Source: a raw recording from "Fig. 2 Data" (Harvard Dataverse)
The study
The authors characterise how long fluorescent proteins take to mature in living cells. In this one time-lapse experiment, three strains share an agarose microfluidic chip: mut1 and mut2 (inferred GFPmut1 and GFPmut2) and MG (inferred non-fluorescent MG1655 parent).

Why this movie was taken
It is one of 20 tracks cropped by the authors from five fields, here track 3 of field 4, strain mut2. Live bacteria (E. coli, inferred) lie in a linear track 100 µm long and 1.2 µm deep, with flow gutters at the ends (layout inferred). Medium is M9-based; logged temperature 34.5 (°C inferred); promoter not recorded. Top panel: phase contrast, cells dark. Bottom panel: GFP-channel fluorescence of the same place and time, brighter meaning more signal, including autofluorescence. 195 frames, one every 3 min (minutes inferred), 0 to 582 min; 0.099 µm per pixel (native unit inferred). No stimulus or medium switch is recorded. Fluorescence is lightly smoothed and background-subtracted per frame, with fixed contrast and no bleaching correction. Uneven background glow may remain, and loose cells outside the track may be another strain.

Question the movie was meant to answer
The record states none for this track alone; in general, how do the cells in the track and their GFP-channel signal behave over time, and does the signal differ between cells?

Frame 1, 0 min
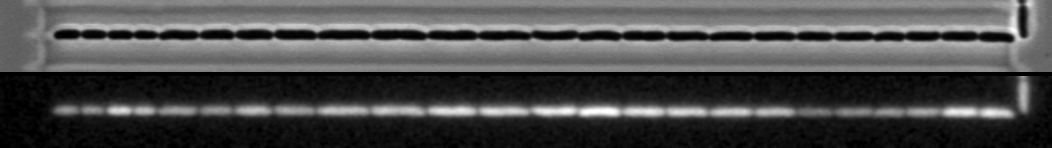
This is a single-file line of bacteria, inferred to be E. coli carrying GFPmut2, growing in an agarose track fed by nutrient medium. Each rod elongates by inserting new wall along its sides and divides at mid-cell. In a confined line, that growth should push neighbours toward the open ends, where flow can carry them away. Inside each cell, GFP is made, folds and then slowly oxidises its chromophore before it glows. The signal therefore reports mature protein, set by synthesis and maturation against dilution by growth, plus some autofluorescence. With no switch recorded, the movie probes how steady that balance is and how far cells differ.

The track is already packed: about two dozen phase-dark rods lie end to end, averaging roughly 4 µm, with short and long cells mixed, as expected if they are at different points in the division cycle. Every cell fluoresces well above the faint glow of a non-GFP track on the same chip, so mature GFP is already present throughout, but levels differ about threefold: a run of four or so dim cells sits beside a bright pair at one track end. Similar neighbours are probably recent sisters that inherited similar GFP pools, though a single frame cannot show ancestry. A fluorescent rod in the adjoining gutter may be an expelled cell or another GFP strain.

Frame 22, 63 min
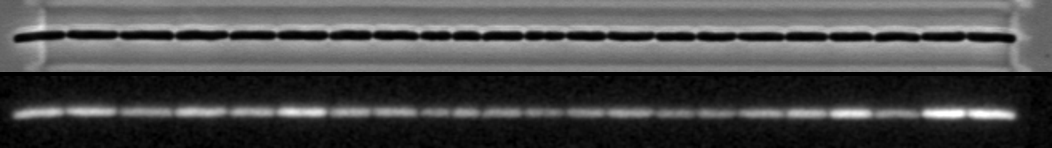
Growth and cell division keep the track full while its occupants turn over. About twenty rods remain after an hour, yet new septa keep appearing. Elongation pushes the cells outward from a point about two-thirds of the way toward the bright pair's end: the dim group moves toward that end and the last of it has left by 48 min, following the original bright pair, gone by 12 min. The bright pair now at that end is therefore a new one, with no sign of recovery in the old pair.

Mid-track, a dim cell seen around 30 min and its neighbours toward the origin give way to a run of several cells, each dimmer than its mother, while brighter cells shift toward the opposite end. Lineages thus carry their GFP level along, but inheritance is not the whole story. The mother of the new pair brightens by about half from 42 to 54 min while it lengthens from about 6 to 8 µm and divides, so its mature GFP roughly doubles in 12 min. A burst of synthesis could do this, since GFPmut2 matures within minutes in other work. The average signal falls by roughly 15% in the first 12 min and then holds, which dilution or bleaching under the imaging light could explain.

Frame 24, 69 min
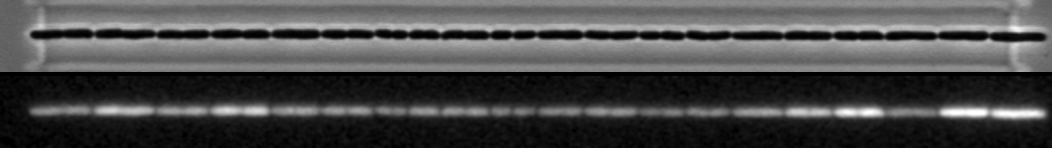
The track loses two cells at the end opposite the bright pair and refills by growth alone. Between 63 and 66 min the outermost rod and its inner neighbour, similarly fluorescent, leave together. They are sisters, probably still joined at their poles, with flow tugging on the exposed one. The dim rod behind them becomes the new end cell and by 69 min reaches the track mouth.

The twenty remaining rods lengthen together by about 13% in 6 min, equivalent to doubling in roughly 33 min. Several near the emptied end now pinch at mid-cell, with similar GFP signal on both sides of the constriction, as expected while daughters share cytoplasm.

The near-stationary cells now lie about three-quarters of the way toward the bright pair's end, so the push starts even farther from mid-track than before, perhaps because drag or flow differs between ends. That pair therefore creeps outward slowly. The dim-to-bright order persists, so transport and growth have not visibly reset cell-to-cell GFP differences.

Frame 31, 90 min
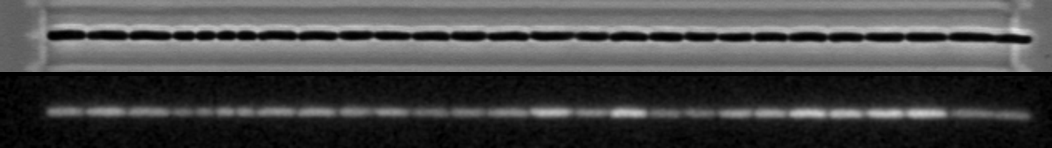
The cells divide in a near-synchronous wave, and mature GFP now separates some sisters. Most rods that were pinching at 69 min become two, leaving roughly 26 shorter rods despite steady losses. Mid-track, two adjacent, fairly dim mothers each yield one daughter that is clearly brighter by 84–90 min and one that stays dimmer. Because the sisters look similar at 78 min, unequal inheritance is a poor explanation; newly made GFP maturing after septation probably is a better one.

At the formerly bright end, the outer rod leaves by 72 min; its neighbour divides, and both daughters slip out together around 78–84 min, exposing a dim pair. The opposite end sheds about eight cells, matching the off-centre growth origin. A retained bright pair near that dim pair fades toward its neighbours' level, as dilution would predict, so growth is partly resetting differences after all. With the brightest lineages expelled and others diluted, the average signal of the line falls by about a quarter between 66 and 90 min.

A rod in the gutter barely fluoresces, suggesting a non-GFP cell, and that even dim track cells carry GFP.

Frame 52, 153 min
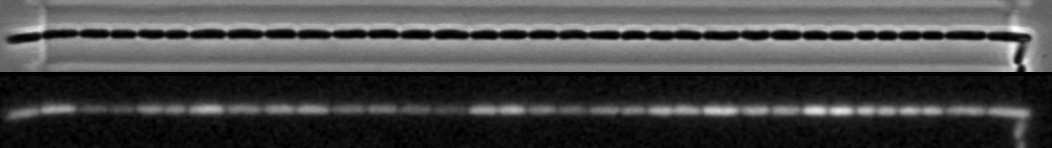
The cells keep outgrowing the track, and the GFP differences between them form and fade over roughly one to two cell cycles. The outer of the two bright mid-track daughters seen at 90 min divides by about 111 min, and its lineage makes four cells by 132 min, fitting a cycle near 30 min. These four separate into a brighter and a dimmer pair. The growth flow carries them to the far mouth, where the brighter pair is gone by 153 min, so lineages are lost by position, whatever their GFP level. The second bright daughter also yields four cells, three of them faded toward average, as expected if dilution outpaces new GFP; the outermost is as dim as its sister at 144 min but brighter by 153 min.

Between them and the near-stationary zone, two sisters look alike and dim around 105–111 min. One brightens by 132 min and then divides into two equally bright daughters. This strengthens the case for uneven synthesis after septation, followed by roughly equal partitioning. The outflow origin stays off-centre. After the fall up to 90 min, the population signal shows no clear drift.

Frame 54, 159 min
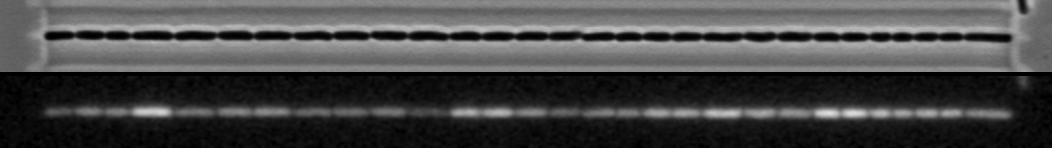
Growth continues with little division: the 29 cells present throughout elongate together by about 10% in 6 min, equivalent to doubling in roughly 42 min, and the only clear septation completes in a cell just outside the outflow origin by 156 min. The pace is uneven. Six short cells on the near-mouth side lengthen by only about 6%, whereas those from the origin toward the far mouth double in roughly 39 min, though six minutes is too short to show whether this lasts.

A cell near the far mouth raises its mature GFP. From 153 to 159 min it climbs by almost a third to become one of the brightest in the line while lengthening by over 10%, so new GFP must outpace dilution; its sister stays dim.

Outflow is stepwise. By 156 min the two outermost cells at the far mouth have gone together, as has the single rod protruding at the near mouth. By 159 min growth has pushed the next far-end cell out, while its similarly dim sister remains. Shared ancestry therefore does not ensure shared exit; flow probably removes whichever cells protrude.

A moderately bright cell about three-quarters of the way toward the near mouth hardly moves, supporting the off-centre growth origin.

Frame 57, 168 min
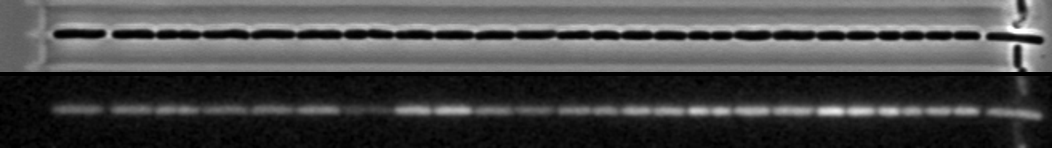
The growing track feeds its brightest cell out of the far mouth without that cell ever dimming. The cell lengthens by about 15% from 159 to 165 min yet keeps its high GFP-channel signal, so new mature GFP is probably offsetting dilution. After the two cells outside it leave by 162 min and a third by 165 min, it becomes the end cell and is gone by 168 min. Its own dim sister now fills the end, supporting loss by position rather than GFP level.

A moderately bright cell beside the near-stationary zone divides by 168 min into two similarly bright daughters, consistent with roughly equal partitioning. Four exits and one division leave 26 cells. Those retained inward from the new far-end cell elongate at roughly a 40-min doubling rate, so growth has not stalled, although the short cells toward the near mouth still lag.

At the near mouth, the undivided end cell juts into the gutter and a gap opens behind it, perhaps because flow is pulling on it. Of the rods passing in the gutter, at least one glows more than the dimmest track cells, so not all of them can be non-GFP cells.

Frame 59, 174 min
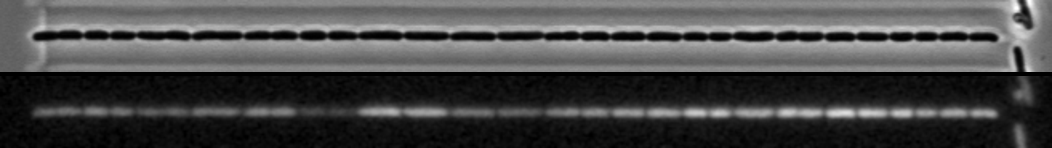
Growth pushes and flow harvests: each mouth loses its end cell while the retained cells refill the track. The far-end rod is gone by 171 min, and its inner neighbour reaches that mouth by 174 min. At the near mouth, growth closes the gap behind the jutting cell by 171 min. That cell is bent and still undivided, and it has left by 174 min. Probably the advancing line pushes it outward and flow then pulls it free. A gutter rod glows about as much as earlier ones did, so it may be this cell or another GFP expresser.

The retained line lengthens by about 11%, equivalent to doubling in roughly 39 min, so growth is steady. Three rods that were single or pinched at 168 min now look like pairs, bringing the count to about 27. One is the dimmest cell: both its daughters stay dim beside the persistent bright pair, supporting roughly equal partitioning and no fast resetting of GFP levels.

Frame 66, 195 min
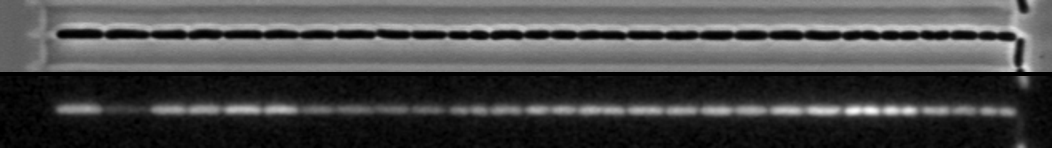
A dim cell turns on GFP while its probable sister stays dim, so cells here can change GFP level within one cycle. Two dim daughters look alike until 180 min. By 186 min the outer one is clearly brighter, and by 195 min it rivals the bright lineage beside its still-dim sister. This corrects my "no fast resetting". Both keep elongating at similar rates, so slower dilution cannot explain the rise. A burst of synthesis in one sister, soon visible because GFPmut2 matures quickly in other work, probably does.

The persistent bright pair divides by 186 min into four similarly bright cells, and the two dimmer cells inward of it also divide, into dim daughters, again fitting roughly equal partitioning.

Growth drives ten cells out of the far mouth in 21 min, leaving the newly bright cell next to exit. A cell protruding from the near mouth is gone by 189 min. The near-stationary zone remains about three-quarters of the way toward that mouth, so growth flow is steady.

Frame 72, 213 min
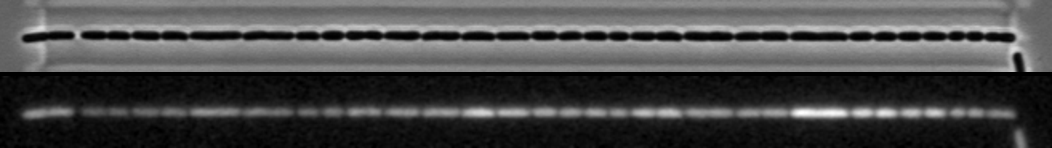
Three cells raise their mature GFP while they grow, which strengthens the case for irregular bursts of synthesis. The clearest sits at the outflow origin. It is moderately bright at 195 min, then lengthens by about half without completing division and becomes the brightest cell by 204–213 min. Dilution during that elongation should have dimmed it, so new mature GFP must be outpacing growth. The second is one of the four dim daughters next to the bright quartet: it is distinctly brighter from about 204 min, while its probable sister stays dim. The third, mid-track, gains about a quarter between 204 and 213 min, more than its sister.

Loss still follows position. The previously switched-on cell leaves the far mouth by 198 min and its dim sister by 201 min. Three of the bright quartet then exit one by one between 207 and 213 min, leaving the last as end cell. At the near mouth, two cells jut out, bend and leave together by 204 min.

Retained cells from the origin toward the far mouth keep doubling in roughly 37 min, against about 55 min near the near mouth, and several dim ones pinch or divide. The outflow origin now lies nearer four-fifths than three-quarters of the way toward the near mouth, so the newly bright cell is well placed to stay.

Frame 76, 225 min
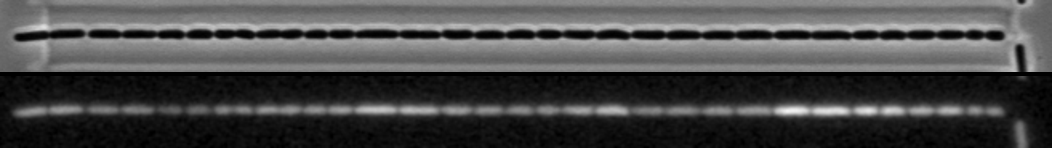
The brightest cell, sitting at the outflow origin, divides by about 222 min and passes similarly high mature GFP to both daughters, as roughly equal partitioning predicts. From mother to daughters the lineage lengthens by about 35% in 12 min but loses little signal, so synthesis probably still offsets much of the dilution. Mid-track, a bright cell behaves differently. It lengthens by roughly a third while its signal falls almost to its inner neighbour's level, so growth probably outpaces new GFP there.

Growth clears the far mouth quickly: the bright end cell or joined pair and a dim neighbour are gone by 216 min, and three more dim cells by 222 min. The long, moderately bright cell behind them now appears as two similar daughters, which reach the gutter by 225 min. The near mouth loses only one protruding cell. Retained cells double in about 36 min, with the origin still near four-fifths. A gutter rod at 216 min shows no signal at all, less even than the faint glow of non-GFP cells, so it may simply have drifted off between the two exposures.

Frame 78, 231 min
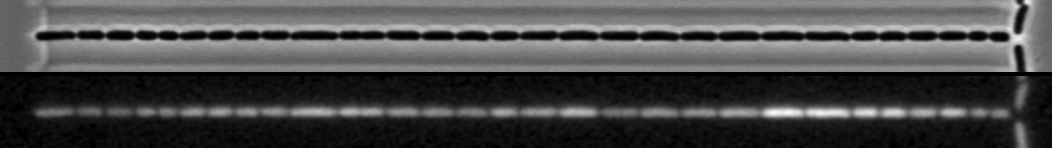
Growth continues to expel cells, but almost entirely toward the far mouth. The two similarly fluorescent end cells, the daughters that had reached the gutter, are gone together by 228 min. The next end cell has left by 231 min, so the cell behind it, followed by a dim pair, is now next to exit.

Cells between that dim pair and the outflow origin lengthen together by about 12%, equivalent to doubling in roughly 38 min, in line with earlier estimates. The brightest sisters lengthen at least as fast and still stand out, so new mature GFP is probably offsetting dilution.

Between these sisters and the near mouth, the short rods barely move or elongate, and none exits. Slower growth there may help keep the origin off-centre, now just beyond four-fifths, though gaps closing and the short interval make this tentative.

Mid-track, the inner cell of the fading bright pair pinches, with similar signal on both sides. The rods in the gutter now glow detectably, so probably not every outside rod is a non-GFP cell.

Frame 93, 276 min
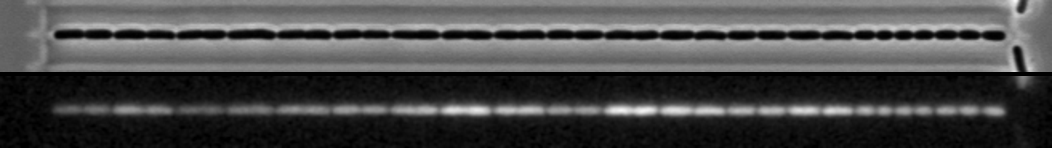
Growth in the line is now clearly uneven. The two brightest sisters each give four cells, and their lineages nearly triple in length in 45 min (doubling about every 31 min). The four cells on their near-mouth side each divide once but lengthen in total by only about half (doubling roughly 75 min), leaving daughters near 2 µm. Slow growth commonly goes with small size in other bacterial work; its cause here is unclear. It firms up the tentative link to the off-centre origin, which stays just beyond four-fifths. Only three cells leave the near mouth, whereas about sixteen lineages have left the far one.

The brightest lineages lose contrast but remain bright, so synthesis has offset part of the dilution. Mid-track, a dim mother divides by 249 min into similar daughters; the inner brightens by 261–270 min and yields two bright daughters, while its sister stays dimmer, again suggesting an irregular synthesis burst.

The 213-min expectation that the bright cell would stay holds only partly: its outer daughter's lineage has been carried toward the far mouth.

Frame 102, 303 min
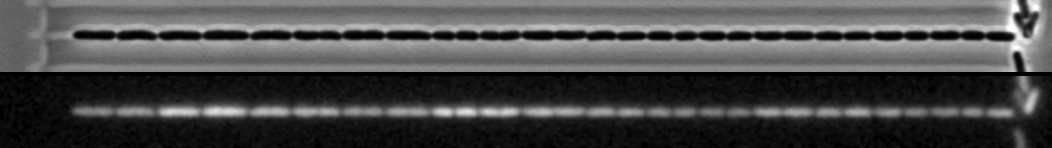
Uneven growth persists, but the slow group near the near mouth has sped up. Its five retained short cells lengthen together by about 40% in 27 min, doubling in roughly 57 min, against 70–80 min over the previous interval. Cells between them and the mid-track bright pair still double in about 34 min, so any growth handicap is probably partly reversible. The outflow origin stays near four-fifths: about twelve cells leave the far mouth, but only two leave the near one, singly by 288 and 300 min.

The mid-track bright sisters nearly double in length and ride almost to the far mouth, yet remain among the brightest cells, so new mature GFP probably offsets much of their dilution. The lineage from the outflow origin fades somewhat as it divides. Between it and the origin, two dim mothers yield four similarly dim daughters by 294 min, again fitting near-equal partitioning.

Gutter rods range from dark to clearly fluorescent, consistent with mixed strains, expelled track cells or both.

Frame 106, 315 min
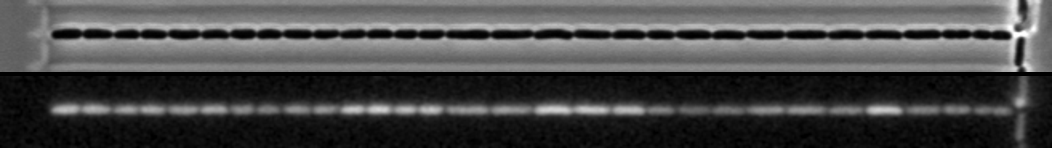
Growth near the near mouth has caught up with the rest of the line. The four retained cells there lengthen together by about 26% in 12 min, doubling in roughly 36 min against roughly 34 min elsewhere, so the earlier handicap looks temporary. The outflow origin moves back to about three-quarters of the way toward that mouth, as a more even push would predict. Two end cells leave there, singly, by 309 and 315 min.

Mature GFP rises in new places. A cell just on the near-mouth side of the origin becomes one of the brightest, as do three adjacent cells mid-track. These lengthen by roughly 30–40% while brightening, so new GFP must outpace dilution. The innermost of the three contrasts with its still-dim neighbour, whereas the other two, perhaps sisters, rise together, so bursts need not be confined to one cell.

The old bright sisters now fade as they divide, suggesting their synthesis no longer keeps up. Both daughters of the outer one leave the far mouth by 315 min, following two dimmer cells.

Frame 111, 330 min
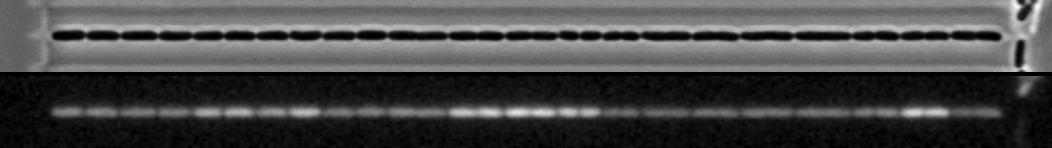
Newly switched-on cells divide while staying bright, so synthesis of mature GFP probably keeps up with most of the dilution. The three bright mid-track cells lengthen together by about a third and become or pinch into six, with similar signal within each pair. The bright cell toward the near mouth also lengthens by about a third and by 330 min appears as two equally bright daughters, again fitting roughly equal partitioning. The older, moderately bright quartet nearer the far mouth keeps fading.

At the near mouth, cells now leave in pairs. Two end cells slide outward together, opening a gap by 318 min; growth closes it by 321 min, and both have left by 324 min. The cell behind them splits into two that repeat the sequence and leave by 330 min. Sisters still joined at their poles and tugged by flow would explain this.

Six cells leave the far mouth. Growth on both sides of the outflow origin doubles length in roughly 35 min, and the origin holds near three-quarters, supporting recovery of the slow group.

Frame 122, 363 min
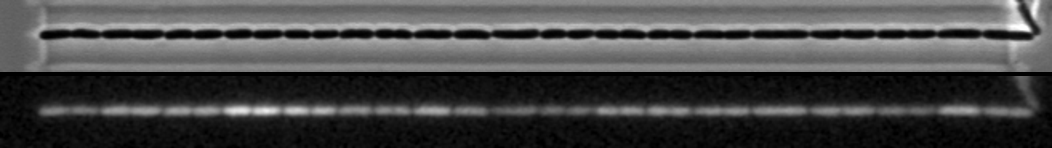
Neighbouring cells that were similarly bright now diverge while growing, so GFP output probably differs even between close relatives. The six-cell bright lineage doubles its total length in about 32 min. Its third cell from the far mouth becomes the brightest in the track by 342–351 min while lengthening, so new mature GFP must outpace dilution. It then splits or pinches into two equally bright halves by 363 min, whereas its sister stays dimmer and most of the others fade, as expected when growth outpaces synthesis. Just inward of the six, a dim cell gains over two-thirds in signal between 342 and 363 min while lengthening by more than half; its sister, equally dim at first, gains much less.

Steady outflow removes all the older quartet; only two dim cells, probably sisters, now separate the bright lineage from the far mouth. At the near mouth, a dim pair slides out together by 342 min, but the bright sisters leave singly, by 351 and 357 min. A similarly bright rod appears just outside as the first goes, probably that cell, supporting expulsion as one source of fluorescent gutter rods. The outflow origin holds near three-quarters.

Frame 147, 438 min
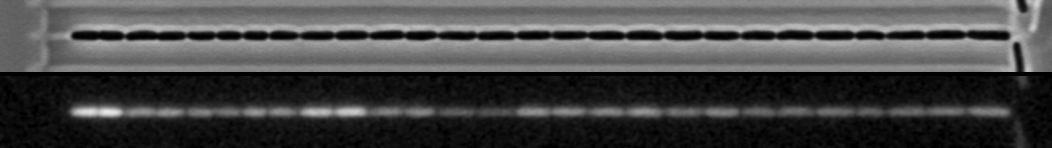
Two separate bursts of mature GFP renew the differences between cells as growth sweeps the older lineages away. Mid-track, one of two adjacent dim cells, probably sisters, becomes the brightest in the line between 402 and 414 min while lengthening by over a third; the other stays dim. Nearer the far mouth, two sisters look alike at 414 min, but by 426 min the outer one is far brighter. Both lengthen, so slower dilution cannot explain the rise, and uneven synthesis probably does. By 438 min each bright cell has formed two similarly bright halves or daughters, again fitting near-equal partitioning.

The low state can also persist: a dim mid-track cell at 363 min divides by 375 min, and its lineage becomes dimmer still through another round before leaving the far mouth between 414 and 426 min. The earlier brightest sisters fade as they elongate and are gone by about 381 min. With them gone, the line's average signal drops by almost a fifth by about 400 min and recovers only in part with the new bursts.

On the far-mouth side of the outflow origin, length doubles in roughly 30 min. The origin remains near 70–75% of the way toward the near mouth, so growth and loss continue with no sign of slowing.

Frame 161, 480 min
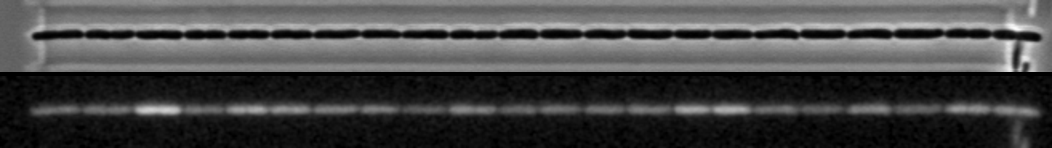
Two more cells raise their mature GFP in separate places, while growth removes the earlier bright lineages. A dim mid-track mother divides by 459 min into similarly dim daughters. The outer one brightens from 465 min and is the brightest cell by 474–480 min, while its sister stays dim. Because the brightening cell lengthens as well, a synthesis burst again explains this better than reduced dilution.

Toward the near mouth, a dim cell brightens by 444–453 min and divides by 459 min into two equally bright daughters. These fade as they elongate and have become the end pair by 474 min. At the outflow origin, by contrast, a moderately bright cell yields two daughters that remain bright through 480 min, so synthesis there probably keeps pace with growth.

Both bright pairs from 438 min have left the far mouth, the inner one fading first. About twelve lineages leave there, against four at the near mouth. Length doubles in roughly 32–35 min on both sides of the origin, which holds near 70%.

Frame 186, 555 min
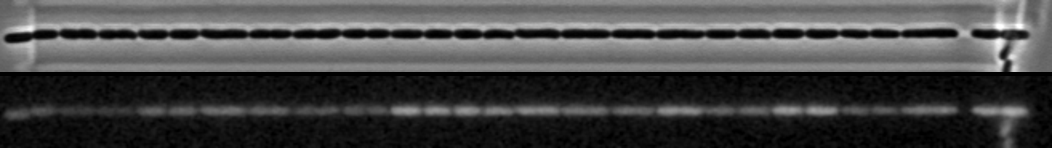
Sister lineages drift apart in mature GFP while growing side by side, so GFP output is probably set cell by cell. At the outflow origin, one of the bright sisters from 480 min forms two similar daughters by 504 min. The inner one's lineage then fades, while the near-mouth one's stays bright and yields two bright cells. This qualifies my view that synthesis there keeps pace with growth. Toward the near mouth, a fairly dim cell divides by 492 min: its outer daughter is clearly brighter by 504 min, whereas the inner one's descendants next to it remain dim. Because both sides of each split elongate, unequal synthesis probably explains this better than unequal dilution.

Mid-track, one bright lineage makes four bright cells by 543 min. A dim lineage from 504 min stays dim through division and approaches the far mouth.

The retained block doubles in 34–37 min, with the origin near 67–70%. About eleven of the 480-min lineages, including the brightest cell, leave the far mouth, against five at the near one, where a bright pair now slides out together.

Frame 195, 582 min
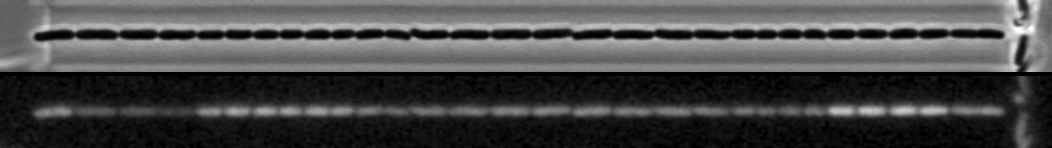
The line still grows, divides and sheds cells at a steady pace at the end of the record, with GFP levels still varying between relatives. The retained cells lengthen about 1.7-fold in 27 min, doubling in roughly 36 min, and the outflow origin stays near 70%. Eight 555-min lineages leave the far mouth. At the near mouth the sliding pair exits together by 564 min, then end cells leave one by one.

The near-mouth bright pair becomes four cells brighter than their mothers: signal rises by about 40% while the lineage lengthens by about 80%, so new mature GFP outpaces dilution. The outer-track mother brightens first, by 564 min, and the other follows by 573–582 min, so sisters can switch out of step and still end up alike. Mid-track, three of the bright quartet give six bright cells, while the fourth, already slightly dimmer, yields two faded ones. A bright cell near the origin also fades as it divides, as dilution would predict.

Near the far mouth, a dim mother divides by 564 min; the outer daughter is brighter by 573 min and now fills the end, while its elongating sister stays dim. This fits another uneven synthesis burst, though promoter activity itself was not measured.

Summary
Bacteria grow end to end in a fed track, dividing into two and pushing surplus cells out of both mouths. About 20–30 cells are present throughout. Most of the line doubles in length about every 30–40 min from 0 to 582 min, with no lasting slowdown. Cells toward one mouth lag, doubling every 55–95 min from about 140 to 290 min, and recover by 315 min. The push starts off-centre, about 66–83% of the way toward the near mouth, so most cells leave by the far one, and exit follows position rather than GFP level.

Mature GFP reflects synthesis and maturation against dilution by growth. Most divisions give similarly bright daughters, typically within about 5% of each other, as near-equal partitioning predicts. Individual cells then brighten while elongating (by 48–54, 90, 159, 195, 204–213, 315, 363, 402–426, 465–480 and 564–582 min), so new mature GFP outpaces dilution, probably through irregular synthesis bursts. Bright lineages later fade or stay bright, and some dim lineages stay dim through several divisions.

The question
The movie answers clearly how the cells behave: they grow and divide at a fairly steady pace, and growth replaces the line continually. It also shows clearly that GFP signal differs between cells, with bright and dim runs at 0, 159, 225, 330 and 582 min. The average signal is not steady: it falls by about a third in the first 100 min, recovers most of that by about 280 min, then falls again and ends about 40% below the start. Sisters differ by a median of about 5% at division, 14% after 18 min and 22% after 39 min, against about 30% for random pairs, so differences mostly rebuild within one to a few cycles. Clear splits occur at 84–90, 180–195, 414–426 and 465–480 min.

The causes are answered only partly. Synthesis, maturation and dilution act together, and promoter activity was not measured. The average's swings are unexplained; a GFPmut1 track on the same chip does not follow them, so a shared change in illumination is unlikely to be the whole cause, but bleaching or a slow change in expression remains possible. Autofluorescence is minor: a non-GFP track on the same chip glows at roughly a tenth of this track's average and less than half of its dimmest cells. Without a recorded synthesis block, this track gives no maturation time.

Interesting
1. Similar dim sisters diverge within 6–15 min while both elongate (180–195 and 414–426 min). Bursty transcription or translation could explain this; plasmid copy-number changes could too, if the gene is on a plasmid. I am confident of the divergence, less of its cause. Only about one sister pair in seven differs by more than 30% after 18 min, so strong bursts are the exception. Test with a second colour from an identical promoter, or mRNA imaging.

2. Following lineages through about 16 doublings shows that position near the outflow origin decides who persists. By about 240 min every cell in the track descends from one of the 24 rods present at the start, and the cells at 582 min trace to a single cell near the origin around 350 min. GFP variation at 582 min therefore arose anew rather than from differences among founders. I am confident of the single founder, less of the exact later ancestor; barcoded strains would test it.

3. Cells near one mouth grew slowly and became short from about 140 to 290 min, then recovered by 315 min. Local feeding, compression or a transient, partly inherited physiological state could be responsible. I am confident of the slowdown, unsure of its cause. Compare neighbouring tracks, reverse the flow, and track single-cell growth rates.

